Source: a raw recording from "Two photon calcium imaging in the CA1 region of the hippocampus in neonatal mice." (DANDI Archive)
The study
The authors imaged CA1 in awake, head-fixed mouse pups aged 5 to 12 days, in most sessions while recording spontaneous movements. They ask how the activity of pyramidal cells and inhibitory interneurons relates to the pup's own movements, and whether this changes with age.

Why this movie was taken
It is one recording of many, made to sample spontaneous activity across ages; this clip was not chosen for its content and may be uneventful. The pup (171029_171110) is at postnatal day 12, genotype listed as 'GadCreGCaMP leak'; the record does not explain this label or say which cells express the indicator. The single grey panel shows GCaMP6s fluorescence in the CA1 pyramidal cell layer; brightening reports calcium rises in active neurons. There is no separate interneuron marker, no stimulus, and no movement times for this clip. It lasts 59.75 s (216 frames, about 0.28 s apart, each averaging 3 raw frames). Pixels are nominally 1 µm after 2x enlargement. The authors motion-corrected it; edges were trimmed, light smoothing applied and contrast fixed. Body movements can shift the focal plane, so not every brightness change need be calcium. Bleaching was not corrected. The picture may be rotated or mirrored.

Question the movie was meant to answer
What spontaneous calcium activity, if any, occurs in the CA1 pyramidal layer at this age, in which cells and when, and how is it distributed across cells and time?

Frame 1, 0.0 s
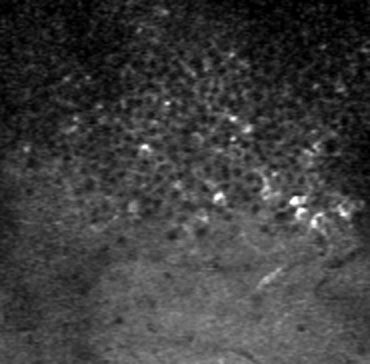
CA1 pyramidal neurons sit here as a tightly packed sheet of cell bodies, seen as a honeycomb of dark, round centres with dim rims, because GCaMP6s is largely kept out of the nucleus and the cytoplasm around it is thin. The sheet gives way to smoother, cell-poor neuropil, where dendrites and axons mingle; the plane probably cuts the curved hippocampus obliquely, and whether this is stratum oriens or radiatum cannot be told. A short bright process in the neuropil is probably a dendrite.

When a neuron fires, calcium enters through voltage-gated channels and GCaMP6s brightens within a few hundred milliseconds, then fades over a second or more. In other work on mouse CA1, the time spent in network bursts peaked at postnatal days 10-12, after synaptic inhibition had emerged, although pairs of cells were only weakly correlated and each burst recruited pyramidal cells almost at random [PMC9762703]. The recording samples which cells fire spontaneously, and whether together.

Most somata are now dim, consistent with low calcium, while a minority are bright, several clustered along the layer's neuropil border. Those could be active, or simply rich in indicator. Some may be interneurons, since the genotype label hints at Gad-driven expression, but so dense a labelled honeycomb means that expression is not confined to them, and no marker tells them apart. One frame cannot separate these; only change over time can.

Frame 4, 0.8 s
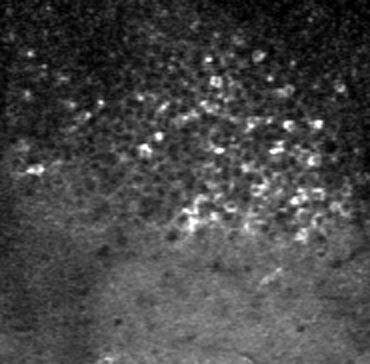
Dozens of CA1 neurons are now recruited within about half a second, probably a shared burst of spontaneous firing. A few lead at 0.3 s, including a cluster at the neuropil border and scattered somata deeper in the layer; many more follow by 0.6 s, and others join by 0.8 s. Several brighten as rings around dark nuclei, as expected when calcium rises in GCaMP-filled cytoplasm. The active cells are interspersed with dim neighbours and no wavefront crosses the sheet, so a common excitatory input, perhaps from CA3 or entorhinal cortex, seems likelier than cell-to-cell spread. The burst is partial: most somata stay dim.

Some border cells bright at the start have faded, which suggests that they had been active earlier, while one bright pair persists. The neuropil also brightens diffusely by about a tenth, which fits calcium in many fine dendrites and axons, plus some out-of-focus light from active cells. The tissue keeps its place to well under a micrometre, so displacement explains little of this. Whether the pup moved is unknown.

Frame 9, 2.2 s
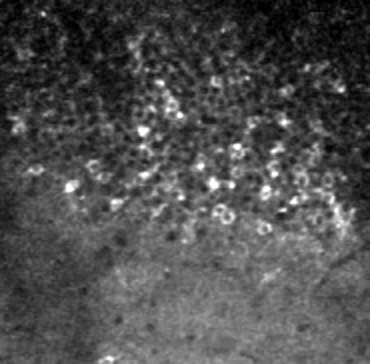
CA1's first burst stops recruiting but barely dims before a second, largely different set of neurons fires. The cluster at the neuropil border fades from 0.8 to 1.7 s, a decline that fits calcium extrusion and slow GCaMP6s unbinding without much renewed firing. Across the layer, though, the active area falls only by about a fifth, because isolated cells keep switching on one after another, including a ring-shaped soma at the border at 1.4 s that stays bright through 2.2 s.

Recruitment then jumps severalfold at 1.9 s and climbs again at 2.2 s, with new cells scattered through the layer, and the neuropil brightens diffusely with it. Cells lit in the first burst mostly do not rebrighten, so successive inputs probably drive different subsets, with feedback inhibition or recent firing perhaps limiting reuse; that is a guess, and a cell still glowing from the first burst could hide a second response. Dark landmarks in the neuropil hold their place while single somata change independently, favouring calcium over focal shift.

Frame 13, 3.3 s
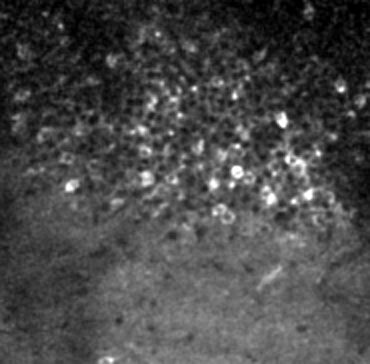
CA1's second burst keeps recruiting neurons until about 2.5-2.8 s, then wanes, so 2.2 s caught its rise rather than its peak. At the peak more than a fifth of the layer is lit and the neuropil glows over 20% brighter than it did at the start, so synaptic drive and dendritic calcium are probably widespread. The last recruits tend to lie farther from the neuropil border, a weak trend rather than a wavefront. Several ring-shaped somata switch on at 2.5 s and dim over the next second, while the border soma active since 1.4 s holds its calcium until 2.8 s and has lost only about a third by 3.3 s.

Firing is staggered even between neighbours. One soma bright at 2.5 s is joined by the cell touching it at 2.8 s, and in another pair the second cell rises at 3.1 s and brightens further at 3.3 s as its partner declines. Such offsets suggest that each neuron crosses threshold on its own balance of excitation and inhibition, within a loosely shared drive; that is a guess.

A few compact cells and a border pair stay bright throughout, through repeated firing or high resting fluorescence. The neuropil process begins to brighten by 3.3 s without moving, probably a calcium rise of its own.

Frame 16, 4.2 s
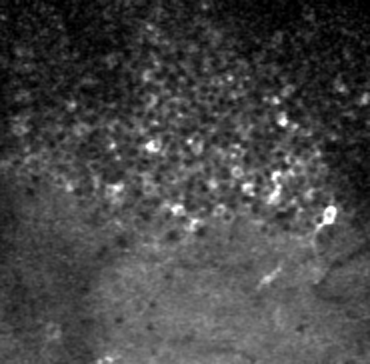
CA1 moves out of the second burst into staggered firing by small groups and single cells. Several somata bright at 3.3 s fade steadily, one shrinking to a dim ring by 4.2 s, as calcium clears, while others take over. Near the border, an elongated soma or pair brightens at 3.6 s and the cell above it peaks by 3.9 s, when two border somata and another deeper cell also switch on.

The strongest event comes between 3.9 and 4.2 s, when a large border neuron, barely visible before, lights up around its dark nucleus, together with a process running into the neuropil. So abrupt a rise probably reflects a burst of spikes, with calcium also entering the proximal dendrite as spikes back-propagate. The steadiness of nearby dark landmarks argues against focal shift. The process could be a pyramidal cell's dendrite, but its shape alone cannot exclude an interneuron.

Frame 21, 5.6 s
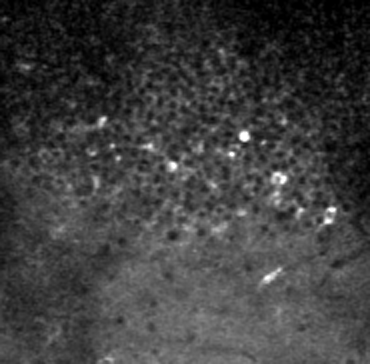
CA1 fires a third, smaller burst and then quietens. At 4.4 s several somata light up together, including an elongated deep cell with a process, a ring-shaped cell and a round soma that reaches full brightness by 4.7 s. Others follow singly, such as two compact cells at 5.0 s. By 5.6 s most have faded and the honeycomb of dark nuclei dominates again, leaving a few cells bright, probably through continued firing or slow indicator decay.

The large border neuron shows how calcium clears: its process fades from 4.7 s while the soma stays bright, then the soma dims around its nucleus. A thin dendrite has more membrane per volume, so it probably extrudes calcium faster.

A neuron lying out in the neuropil brightens from 4.2 s, peaks at 4.4 s with short processes leaving its ringed soma, and fades over the next second. Its position outside the layer makes an interneuron plausible, perhaps recruited by the same drive, but no marker confirms it. The short neuropil process meanwhile brightens steadily, from about 1.7 to over 2 times its surroundings between 4.2 and 5.6 s, without moving. That smooth rise, as the somata fade, fits calcium building up in this dendrite rather than drifting focus.

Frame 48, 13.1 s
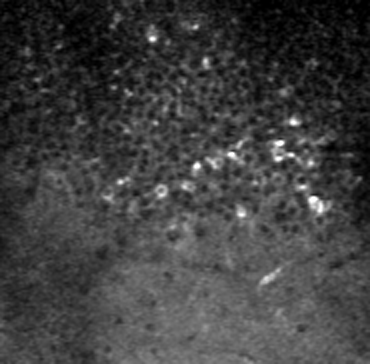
CA1 falls nearly silent, then becomes active again. By 8.1 s almost every soma has dimmed to the honeycomb baseline, including the bright round cell and the border cells, so most of their earlier brightness was elevated calcium rather than abundant indicator. The neuropil process peaks only at about 6 s, as the layer quietens, then fades through the lull and beyond, so its calcium outlasts the somatic signals by several seconds.

A few cells light up at 9.4 s, and a scattered group by 10.6 s. Much of that group has dimmed by 11.7 s as other cells and deeper somata brighten; by 13.1 s another set forms a loose band across the layer. From 10.6 s the number of active cells holds almost steady while its members change, so this is one long relay rather than separate volleys; it would fit shared input reaching changing subsets. Reuse does occur: a ring-shaped soma active at 5.6-6.7 s is nearly dark at 8.1 s, bright again at 10.6 s, then a faint ring, so earlier firing does not exclude it for long.

At 13.1 s the flank beside the band looks smooth, but its texture is much as it was in the lull and the tissue has not shifted; those cells are probably just quiet. Whether a movement accompanied the activity is unknown.

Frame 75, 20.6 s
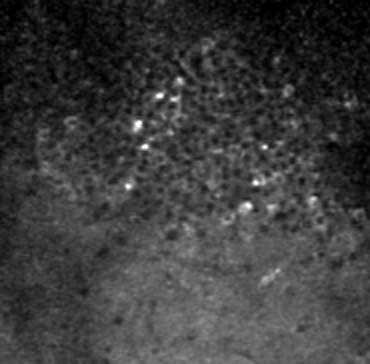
CA1 ends its long relay, falls into the deepest silence so far, and then starts firing again. The band of cells active at 13.1 s has largely faded by 14.5 s, when dozens of other somata are bright across the layer, so activity holds by turnover until its last moment. Recruitment then stops: most of these cells are dim by 15.6 s and the sheet is almost dark from 16.7 to 17.8 s, with its honeycomb still sharp, so lost focus cannot explain the lull. One compact soma declines steadily from 14.5 to 16.7 s, as expected if calcium clears without much new firing.

The silence is not absolute, since an elongated flank cell fires alone near 16 s. Firing resumes in a few neurons at the neuropil border by 18.1 s and includes deeper cells by 19.5 s. By 20.6 s the set has turned over: a bright border soma fades as its neighbour, faint at 19.5 s, takes over. This strengthens the case for intermittent shared drive reaching changing subsets, with inhibition perhaps helping to end each episode; neither is measured here. The tissue stays in place throughout, so the turnover reflects calcium.

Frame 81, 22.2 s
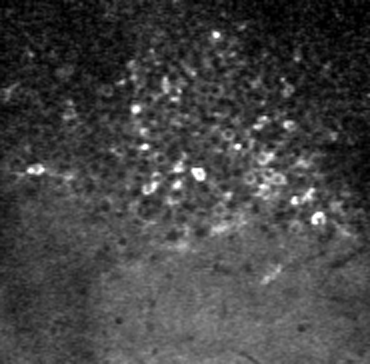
CA1 builds a new burst in steps as the earlier set decays. The cells active at 20.6 s dim over the next half second, while single neurons take over: a compact soma deeper in the layer appears at 20.8 s and stays bright, and a ring-shaped border cell peaks at 21.1 s, then fades. Recruitment accelerates after 21.4 s. A large mid-layer soma, indistinct at 21.4 s, is brilliant by 21.7 s; several neurons beside it follow at 22.0 s, and a second cluster farther along the layer by 22.2 s. Successive local groups could reflect shared afferents arriving at slightly different times, but no continuous wavefront links them.

A neuron on the layer's flank brightens with processes extending both ways along the border, faintly at 21.4 s and strongly by 21.7 s. The same site fired at 0.6 s in the first burst and was silent in between, apart from a faint rise near 19 s, so it is recruited by some network bursts and skipped by others. Its orientation makes an interneuron plausible, but does not prove it. Diffuse brightening at the border may be calcium in fine processes. The tissue does not shift, and such abrupt, isolated rises are calcium.

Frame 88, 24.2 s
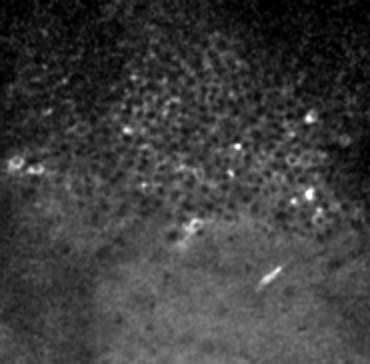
CA1's burst peaks by about 22.8 s and then ends without all its cells stopping together. Recruitment continues to 22.8 s, when a ring-shaped soma and a cell in the border cluster brighten, while the large mid-layer soma is already declining; it is a faint ring by 23.6 s. That graded fade in place fits calcium clearance after firing stops. Most of the layer is back to its honeycomb by 23.9 s.

A few cells outlast the burst or fire late. A compact soma, absent at 22.8 s, is brilliant at 23.3 s and dims only slowly. By 24.2 s a ring-shaped soma at the neuropil border lights up with a process, and another appears beside the flank neuron, whose own processes have faded faster than its soma. These look like isolated firing, perhaps from cells escaping shared inhibition.

The neuropil process joins these late events. It climbs by about a third relative to its surroundings between 22.8 and 23.6 s, in place, and is already starting to decay by 24.2 s. That time course is a calcium transient in the dendrite, starting as the somatic burst ends, much as it rose late in the activity at 4-6 s.

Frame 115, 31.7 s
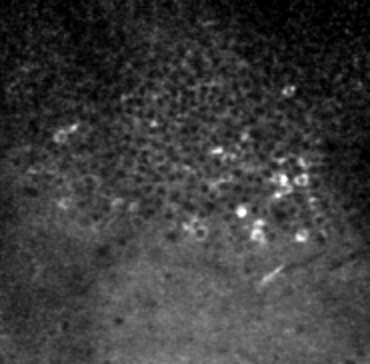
CA1 sinks into a lull of several seconds, then fires a new burst. Most cells active at 24.2 s have dimmed by 25.6 s, and by 29.2 s the layer is nearly all quiet honeycomb. The silence is not complete: beside the ringed border soma lit at 24.2 s, its neighbour, then a dark disc, gains a bright rim that persists through the lull, perhaps from sustained firing or high resting calcium.

A small soma brightening at 29.2 s intensifies by 30.6 s, when a round soma, a ringed cell with a process and several others join. By 31.7 s the ringed cell and its process have nearly faded, while the round soma persists and a tight group of somata lights up nearby. Reuse is again clear: an elongated flank cell and a border soma, both bright at 25.6 s, fade and rebrighten by 30.6 s. Intermittent shared drive therefore probably selects partly overlapping sets. The honeycomb stays sharp, so focal shift is unlikely to explain this cycle.

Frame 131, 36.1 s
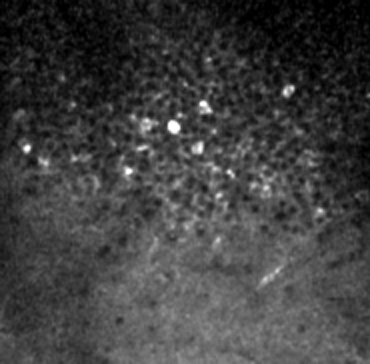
CA1 hands the burst from one set of neurons to another at a steady level, then fires a broader burst. By 32.5 s the tight group has largely faded while a mid-layer soma and two border neurons brighten, one with a process running into the neuropil. The mid-layer soma declines by 33.1 s as the cell touching it rises, again suggesting individual thresholds within a loosely shared drive.

Far out in the neuropil, a multipolar neuron appears with several processes at 32.5 s, fades to a thin ring by 33.1 s and is almost gone by 33.9 s. It is the same cell that fired at 4.4 s, now with the same soma and processes, so it responds briefly and rarely. Its position and shape make an interneuron plausible, without proving it.

The number of active cells hardly changes from 32.5 to 34.2 s, then rises by about half by 34.7-35.0 s. A border soma flares at 33.3-33.6 s and, as it fades, a thin line lights up at 34.5-34.7 s between it and the neuropil process. That process could be its dendrite, although its earlier calcium rises came without this soma. Most border cells then dim, while activity by 36.1 s favours scattered deeper somata. One ringed soma intensifies to a filled disc, perhaps through very high calcium and display clipping.

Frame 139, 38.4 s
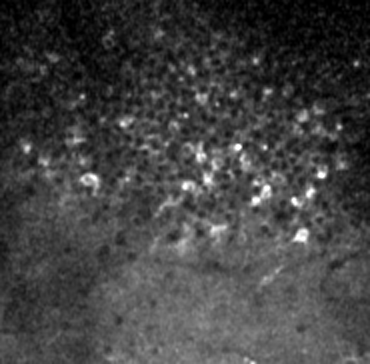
CA1 does not fall silent after the broad burst. It sustains activity for more than two seconds by passing firing from cell to cell, increasingly toward the neuropil border, and then steps up. The deeper soma that was a filled disc at 36.1 s fades to a ring around its dark nucleus by 37.0 s, supporting very high calcium, rather than a different cell type, as the reason it looked filled.

Two touching mid-layer neurons fire by 36.4 s and decay over about a second. A compact soma flares by 37.5 s beside a ringed cell already lit at 37.2 s, and more somata join by 38.1 s. One border neuron brightens from a short, process-like streak at 37.5 s to a full ring with a hooked process by 38.1 s. At 38.4 s recruitment almost doubles, and a large border soma appears abruptly, probably with a spike burst.

Staggered afferent input, perhaps with local recurrent excitation, could prolong such an episode, and a stronger volley could explain the final step. The neuropil process dims gradually while the somata brighten, so it follows a course of its own; the tissue itself does not shift.

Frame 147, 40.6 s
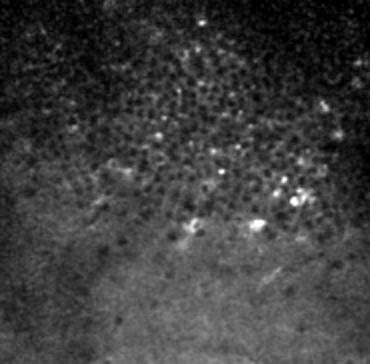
CA1 brings its prolonged episode to a peak, ends it, then starts a smaller one near the neuropil border. Firing is strongest at 38.6 s, then recruitment collapses and dozens of somata dim together by 39.2 s; much of the layer is honeycomb by 39.7 s. The large border soma and the hooked ring fade gradually in place, as calcium clearance predicts. So widespread a decline suggests that shared excitation stopped or inhibition took over.

The restart is staggered. A border neuron outlines its nucleus and lights a process by 39.7 s, strengthening by 40.3 s. Another border soma, only a faint streak until then, flares at 40.6 s. Nearby, one compact neuron active at 38.6 s dims, returns as a ring at 40.3 s and fills by 40.6 s while neighbours join, so a cell can be recruited again within about two seconds.

One compact soma, bright since 37.5 s, dims steadily from 39.2 s and is faint by 40.3 s. Its signal halves in a little under a second, as quickly as other well-loaded cells here, so its firing simply stopped.

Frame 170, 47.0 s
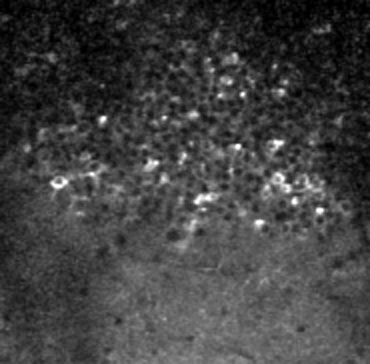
CA1 drops into another brief lull, then rebuilds toward a broad burst through several changing groups. The border group active at 40.6 s has mostly faded by 41.7 s, and the layer is nearly all dim honeycomb at 42.0 s. A handful of somata fire from 42.2 s, and at 43.1 s a short volley roughly doubles the number of active cells, spread across the layer. It fades within about a second, giving way to ringed somata, some deep in the layer, at 44.7 s. Recruitment picks up again at 45.3 s, widens by 45.9 s, and by 47.0 s dozens of cells are bright across the sheet, including a large ringed flank soma.

Some neurons are reused: a border soma and a compact cell, both bright at 40.6 s, dim and then rebrighten by 45.9 s. Another compact soma fires at 43.1 s, decays to a quarter by 44.7 s and is brilliant again at 45.9 s. This fits weak shared drive first reaching the most excitable cells, then strengthening; that is a guess.

The neuropil process has been fading slowly since about 36 s and is barely visible at 47.0 s. So gradual a loss could be falling calcium or very slow drift in depth, but neither would produce the abrupt rises of single somata.

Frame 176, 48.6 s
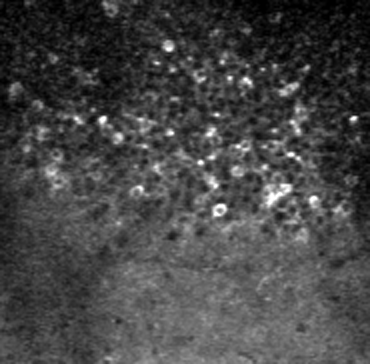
CA1 does not let the broad burst collapse. It sustains it by relay, with new neurons firing as earlier ones decay, then recruits another large set. The ringed flank soma bright at 47.0 s fades steadily in place over the next second, while by 47.2 s other ringed somata light up near the border and an isolated cell fires far on the opposite side of the layer. A mid-layer soma flares to a filled disc between 47.5 and 47.8 s and stays bright to 48.4 s, probably after a strong spike burst. By 48.6 s activity extends into adjoining cells. A round soma joins at 48.1 s, and a border neuron that was only a faint ring at 48.4 s is brilliant at 48.6 s.

Many compact deeper somata also appear together at 48.6 s, when recruitment more than doubles in a single step. A fresh shared input is plausible, perhaps before inhibition could end the episode. Dark landmarks keep their place and depth of contrast through this step, so it is a real volley of firing rather than a change of focus.

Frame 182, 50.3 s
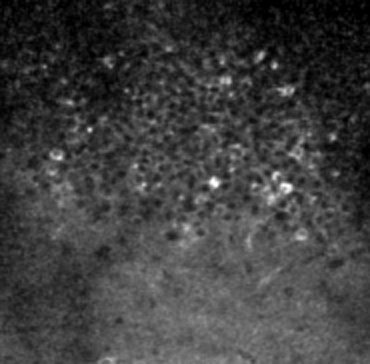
CA1 carries the burst to its peak between about 48.9 and 49.5 s, then lets it die almost everywhere. A mid-layer soma flares to a filled disc by 48.9 s as a border neuron also lights up, and the border cluster gains ringed members by 49.2 s. Recruitment then thins: a flank soma peaks near 49.5 s, and an elongated deep cell brightens with a process at 49.7 s. By 50.0 s almost no new cell fires.

The brilliant border ring of 48.6 s fades to a faint outline in about a second, while one cluster soma shrinks from a filled disc at 49.5 s to a ring around its nucleus by 50.3 s, again fitting calcium clearance. The shared decline after 49.5 s suggests that excitation waned or inhibition took over, leaving a few strongly loaded cells still bright.

The brightest cells lose at most about half their signal from one moment to the next, which calcium clearance and indicator unbinding can explain once spiking stops. The honeycomb stays clear and in place, so the general dimming is a fall in firing.

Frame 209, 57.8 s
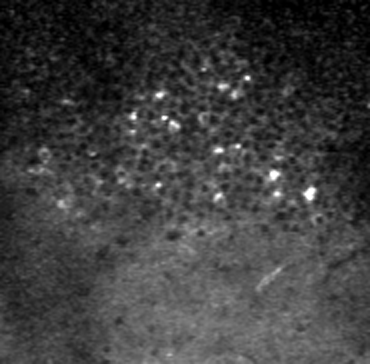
CA1 completes the burst's decline, idles for about four seconds, then recruits dozens of cells almost at once. By 51.7 s most somata have dimmed, and at 52.8 s only a few compact cells, an elongated flank cell and a border ring stand out from a sharp honeycomb. The flank cell had fired alone at 51.7 s, as it did during earlier lulls near 7, 16 and 27 s. The border ring brightens slowly from about 50 to 53 s and persists until 55.3 s, when the soma touching it flares; sustained firing could explain so slow a rise.

A few cells lead at 55.3 s. At 55.6 s the number of active cells triples within a single 0.28 s step, scattered over the whole layer, and the neuropil brightens diffusely too. So abrupt and widespread an onset points strongly to a shared input. The tissue does not jump, so it is not a movement artefact, though whether the pup moved is unknown.

Reuse is clear near the border. One compact soma is bright at 52.8-53.9 s, dims by 55.3 s and rebrightens by 56.7 s. Above it, a neuron ringed at 53.9 s fades, and its touching neighbour fires at 56.4 s. By 57.8 s the volley has waned and a smaller, different set is active, including many deeper somata, as a deep ring bright at 55.3-56.7 s fades.

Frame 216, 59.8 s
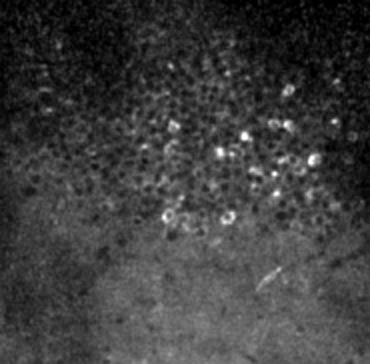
CA1 prolongs its last burst by relay to a peak near 58.9 s, and the recording ends as it wanes, before the layer falls silent. An elongated mid-layer soma, indistinct at 57.8 s, is brilliant by 58.1 s beside an already active cell, then fades over more than a second. Many deeper compact somata dim while new cells join by 58.9 s. A border neuron that is only a faint ring then flares at 59.2 s, and another border ring lights up as late as 59.8 s. On the flank, one strongly loaded soma dims to a weak ring as the neuron near it fills at 59.2 s and stays bright, again suggesting staggered thresholds within shared drive. The tissue stays in place and the honeycomb is steady, so these rises are calcium.

Over this minute, CA1 alternates partial bursts with lulls, using changing, partly overlapping sets of cells. Whether movement drives them, and which cells are interneurons, remains untested here.

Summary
CA1 pyramidal neurons fire when excitatory input outweighs inhibition. Calcium then enters, GCaMP6s brightens the cytoplasm around the dark nucleus, and strong signals here halve in about a second as calcium is cleared. In this minute the layer alternated partial bursts with lulls. A first burst at 0.3-0.8 s ran almost directly into the largest event of the recording, peaking at 2.5 s, with a smaller volley at 4.4-4.7 s before near silence at 8 s. Activity returned as a long relay at 10.6-14.5 s, a burst peaking at 22.8 s, a smaller one near 31 s, a broad episode from 34.5 s that peaked at 38.6 s, a short volley at 43.1 s, a second large burst peaking at 48.9 s, an abrupt volley at 55.6 s and a last relay peaking near 58.9 s. The layer was quiet near 8, 17.5, 29, 42 and 52.8 s. Longer episodes continued by relay, with new cells firing as earlier ones dimmed. Sets changed between bursts, and successive sets mostly shared one to two times the cells expected from random draws. No continuous wavefront crossed the sheet. Shared input reaching excitable subsets, with inhibition helping to end episodes, is a plausible mechanism, but neither was measured. It fits other work in which bursts at this age recruit CA1 pyramidal cells almost at random [PMC9762703].

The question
The movie answers this largely. Spontaneous activity is clear: scattered somata, many of them rings around dark nuclei, brighten and fade independently against a steady honeycomb. It is partial and clustered in time. Of roughly 900 sources that lit up at some point, about 40% were bright near 2.5-2.8 s, about 20% at 48.9 s, about 16% at 22.8 s, around 10% in the smaller bursts and about 1% in the lulls. The figure for 2.5 s is somewhat inflated by diffuse neuropil brightening. Active cells lie throughout the layer, including its neuropil border. Cell identity stays unresolved without an interneuron marker. The tissue stayed in place to about 0.2 µm, without the larger jumps that accompany recorded startles in another pup's recording, so focal shift explains little of the turnover, although very slow drift in depth cannot be excluded. Without movement times, no link to movement can be established.

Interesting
1. CA1 lulls recurred every 9-13 s. This might reflect slow changes in behavioural state or afferent drive. Confidence is low, because there are only five lulls. Long recordings with movement tracking and local field potentials, compared against shuffled traces, would test it.

2. Nearby sources fired in the same 0.28 s step about 1.6 times as often as distant ones, even 14-20 µm apart, and some touching neurons fired in sequence, as at 2.5-2.8 s and 32.5-33.1 s. Shared afferents, local coupling or light spread between neighbours could produce this. Confidence is moderate in the excess and low in its cause. Faster imaging with neuropil subtraction, followed by single-cell stimulation, would separate these explanations.

3. A multipolar neuron in the neuropil fired at 4.4 s and again at 32.5 s, and a flank cell with processes running both ways fired at 0.6, 21.7 and 56.4 s. They may be interneurons recruited by some network events. Confidence is low to moderate. A red Gad marker or post hoc staining would test this.

4. A few structures rose when the population fell. The neuropil process brightened as activity waned at 4-6 s and 23-24 s, and an elongated flank cell fired in or beside lulls, at 7, 16, 25, 27, 40 and 51.7 s. They might be driven by other inputs or released from inhibition. Confidence is low, since they were picked out from hundreds of sources and chance could yield as many. Longer recordings would show whether the pattern holds.

